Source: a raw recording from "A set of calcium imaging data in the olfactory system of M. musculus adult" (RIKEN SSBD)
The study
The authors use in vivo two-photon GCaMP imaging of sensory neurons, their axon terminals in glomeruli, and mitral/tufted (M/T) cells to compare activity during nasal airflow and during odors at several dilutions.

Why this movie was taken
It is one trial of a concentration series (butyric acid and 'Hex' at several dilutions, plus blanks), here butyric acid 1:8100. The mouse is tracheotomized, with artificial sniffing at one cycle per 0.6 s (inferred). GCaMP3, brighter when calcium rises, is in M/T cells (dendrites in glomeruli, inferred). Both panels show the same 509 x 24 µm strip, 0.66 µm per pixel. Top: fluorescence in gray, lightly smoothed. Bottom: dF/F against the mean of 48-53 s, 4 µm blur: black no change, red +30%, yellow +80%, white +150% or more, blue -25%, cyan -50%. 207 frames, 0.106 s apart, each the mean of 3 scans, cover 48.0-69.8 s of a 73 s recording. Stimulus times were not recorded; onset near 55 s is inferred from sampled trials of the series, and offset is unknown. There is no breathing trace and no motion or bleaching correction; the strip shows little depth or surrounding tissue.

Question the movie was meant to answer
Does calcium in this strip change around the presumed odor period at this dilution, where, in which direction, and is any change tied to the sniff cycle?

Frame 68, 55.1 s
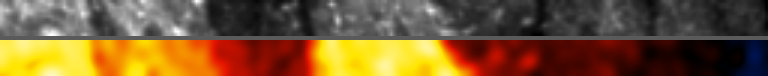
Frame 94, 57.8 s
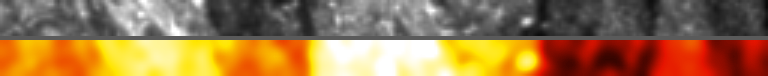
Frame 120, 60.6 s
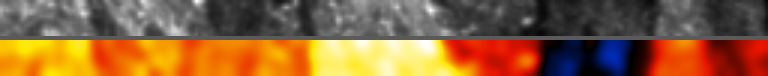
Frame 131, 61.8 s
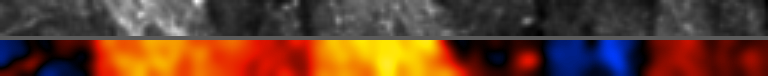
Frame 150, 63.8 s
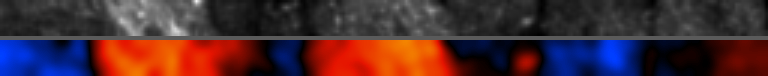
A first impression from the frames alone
One odor-driven glomerular group loses its sniff rhythm during the odor, then regains it at an earlier phase. Frames and traces in the notes show: the branches peak near 125% at 56.3 s and fade smoothly with almost no 0.6 s cycle, while the tufts directly beyond them swing about 20% either side. The cycle returns from about 60 s and is large after 61.8 s, peaking about 0.15-0.2 s earlier than before the odor. Its return at a similar average calcium argues against simple indicator saturation late in the odor, less so at the early peak. Established: mitral and tufted cells can differ in sniff phase, and phase advance is reported for odor-excited mitral cells (PMC7378796). Inference: the flat interval may be the crossover, with an early and a late group of dendrites sharing the glomerulus and cancelling in the summed signal. Alternatively, glutamate release may simply fill the whole sniff.

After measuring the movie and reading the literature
Sniff rhythm vanishes then returns half a cycle off
In one trial, when a weak butyric acid odor arrives, one patch of mouse smell-relay dendrites brightens strongly but stops pulsing with each sniff for about three sniffs; the pulse then returns weakly, about half a cycle off its old timing, while its neighbours keep pulsing.

Mitral and tufted cells of the olfactory bulb pulse with each sniff even in clean air. Here one territory of branching dendrites (about 60 um wide) pulses by 16% of its mean before odor. When 1:8100 butyric acid presumably arrives at 55 s, its fluorescence triples and the pulse falls to 0.5±0.4% at 56.0-57.7 s, about three sniffs, in all 15 analysis variants. Adjacent strips of this territory account for all 6 nulls among 23 excited rhythmic strips: one event, in one trial of one mouse. Neighbours keep pulsing. The observation is confirmed.

From about 57 s a weak rhythm returns at a phase shifted 0.30 s, half a cycle, against a stable right-hand territory (0.24 s against the left one). Near 61.5 s it moves to a 0.18-0.19 s advance and becomes large.

The mechanism is untested: no repeat, breathing trace, voltage, glutamate or faster sensor. Against a purely neural account, sniff modulation relative to the mean also falls in all 34 excited strips of the two Hex movies, so mild sensor compression may contribute. It cannot explain the null: at matched fluorescence the same branches keep 8-10% modulation in 2 of 2 Hex trials, against about 1% here. Clipping, lateral motion and three-scan averaging (95% of the rhythm passes) do not produce it; axial motion is untested.

The first reader's two cancelling groups fail as resolvable processes: pixels show only noise, while injected opposed stripes 4 um wide at 4% are detected. Mixing near 2 um, or cancellation within the same dendrites, survives (0.35). Drive filling the sniff (0.40) fits the flatness but not, alone, the half-cycle return. In butyric 1:100 the same branches shift 0.26 s with almost no excitation and no null: rephasing by this odor does not need tonic drive, yet neither does it always pass through a null.

The branch null is absent from 4 of 4 other movies, but only the 2 Hex movies drive the branches comparably. A second territory in butyric 1:100 shows a near-null, a weak parallel.

The nearest opened paper, PMC8059884, already shows odor-specific loss of respiratory coupling in single glomeruli in glutamate signals. PMC3432043 shows sign changes of respiratory voltage oscillations with odor. Left as new is the sequence of null and half-cycle return in calcium within one trial. Iwata et al. 2017, the likely source, was not readable; the file label suggests this trial is in its Fig. 6/S6. I score it as a new case of a known kind.

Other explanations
1. Resolvable dendrite groups of opposed phase cancelling in the sum (reader's idea): 0.07. Against: no pixel rhythm above noise in the flat window; injected 4 um opposed stripes of 4% raise pixel amplitude 0.0128 to 0.024, and cancellation needs about 5%. At 57.9-59.6 s strips from x 100 to 180 agree on 0.27-0.31 s. Not excluded: mixing near 2 um (invisible up to 8%).

2. Opposed or differently timed drives cancelling within the same or finely mixed dendrites: 0.35. For: half-cycle return through a uniform null; the butyric 1:100 phase shift without strong excitation; PMC3432043. Against: no second harmonic (0.0015±0.0043; weak, since GCaMP3 is slow); in butyric 1:100 the shift shows no null.

3. Drive filling the whole sniff, with an advanced rhythm emerging as it adapts: 0.40. For: flatness everywhere; generally lower modulation under strong drive; PMC8059884. Against: does not itself give the 0.30 s phase or the later move to 0.40 s.

4. Saturation, clipping or gamma as the whole cause: 0.05; as partial contributor: about 0.4. Against: 2 of 2 matched Hex trials. For: general fall in relative modulation.

5. Motion, focus or pump change: 0.03. Neighbours keep rhythm; axial motion untested.

6. Out-of-focus signal of another glomerulus with opposed rhythm: 0.05. Null is uniform and confined to the territory; depth not sampled.

7. Averaging or excerpting: 0.01. Three-scan averaging keeps 95% of a 1.667 Hz signal and 81% at 3.33 Hz, the same for neighbours; the strip is an unprojected single plane.

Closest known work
NEAREST: PMC8059884 (opened), two-photon glutamate imaging on mitral/tufted dendrites. Same: tonic increases without respiratory modulation in many glomerulus-odor pairs; the same glomerulus coupled for one odor and not for another; neighbours differ; coherence at 2 Hz falls with concentration (0.86, 0.75, 0.56). Differs: glutamate, not calcium. Left as new: a null followed, within one trial, by a return about half a cycle off, in calcium; the passages read do not describe this.

PMC3432043 (opened): intracellular recordings in freely breathing rats. Same: 4 of 6 cells with positive respiratory voltage oscillations became negative during odor; a model gives a flat 'silent oscillation' when excitation and inhibition balance. Differs: single-cell voltage; spike timing mainly followed afferent input, which weakens transfer to calcium.

PMC7378796 (opened): putative mitral-cell spikes advance from 269 to 207 ms with odor. Differs: about 60 ms, no null; here 180-300 ms.

PMC6597857 (opened): inhalation-linked suppression and prolonged responses under artificial inhalation; no null and return in the passages read.

Iwata et al. 2017 (not opened): likely source.

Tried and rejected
- Opposed processes at 4 um or larger: rejected with injected controls; finer mixing untestable.
- Saturation as sole cause: rejected at matched fluorescence in 2 of 2 Hex trials; partial compression not rejected.
- Window or trend choice: 15 of 15 variants keep the null.
- Frequency choice: absolute phase of the weak rhythm varies 0.22-0.35 s for 1.655-1.675 Hz, but phase against R2 stays 0.25-0.26 s.
- Butyric 1:100 second territory as a full replicate: rejected; it is a near-null with residual 0.018±0.006, and off-frequency amplitudes up to 0.032 make later windows less certain. My earlier wording was too strong.
- Second harmonic: none seen, weak test.
- Lateral motion: too small.
- Same-odor repeat: file _5 not available. Source paper not found; searches used up.

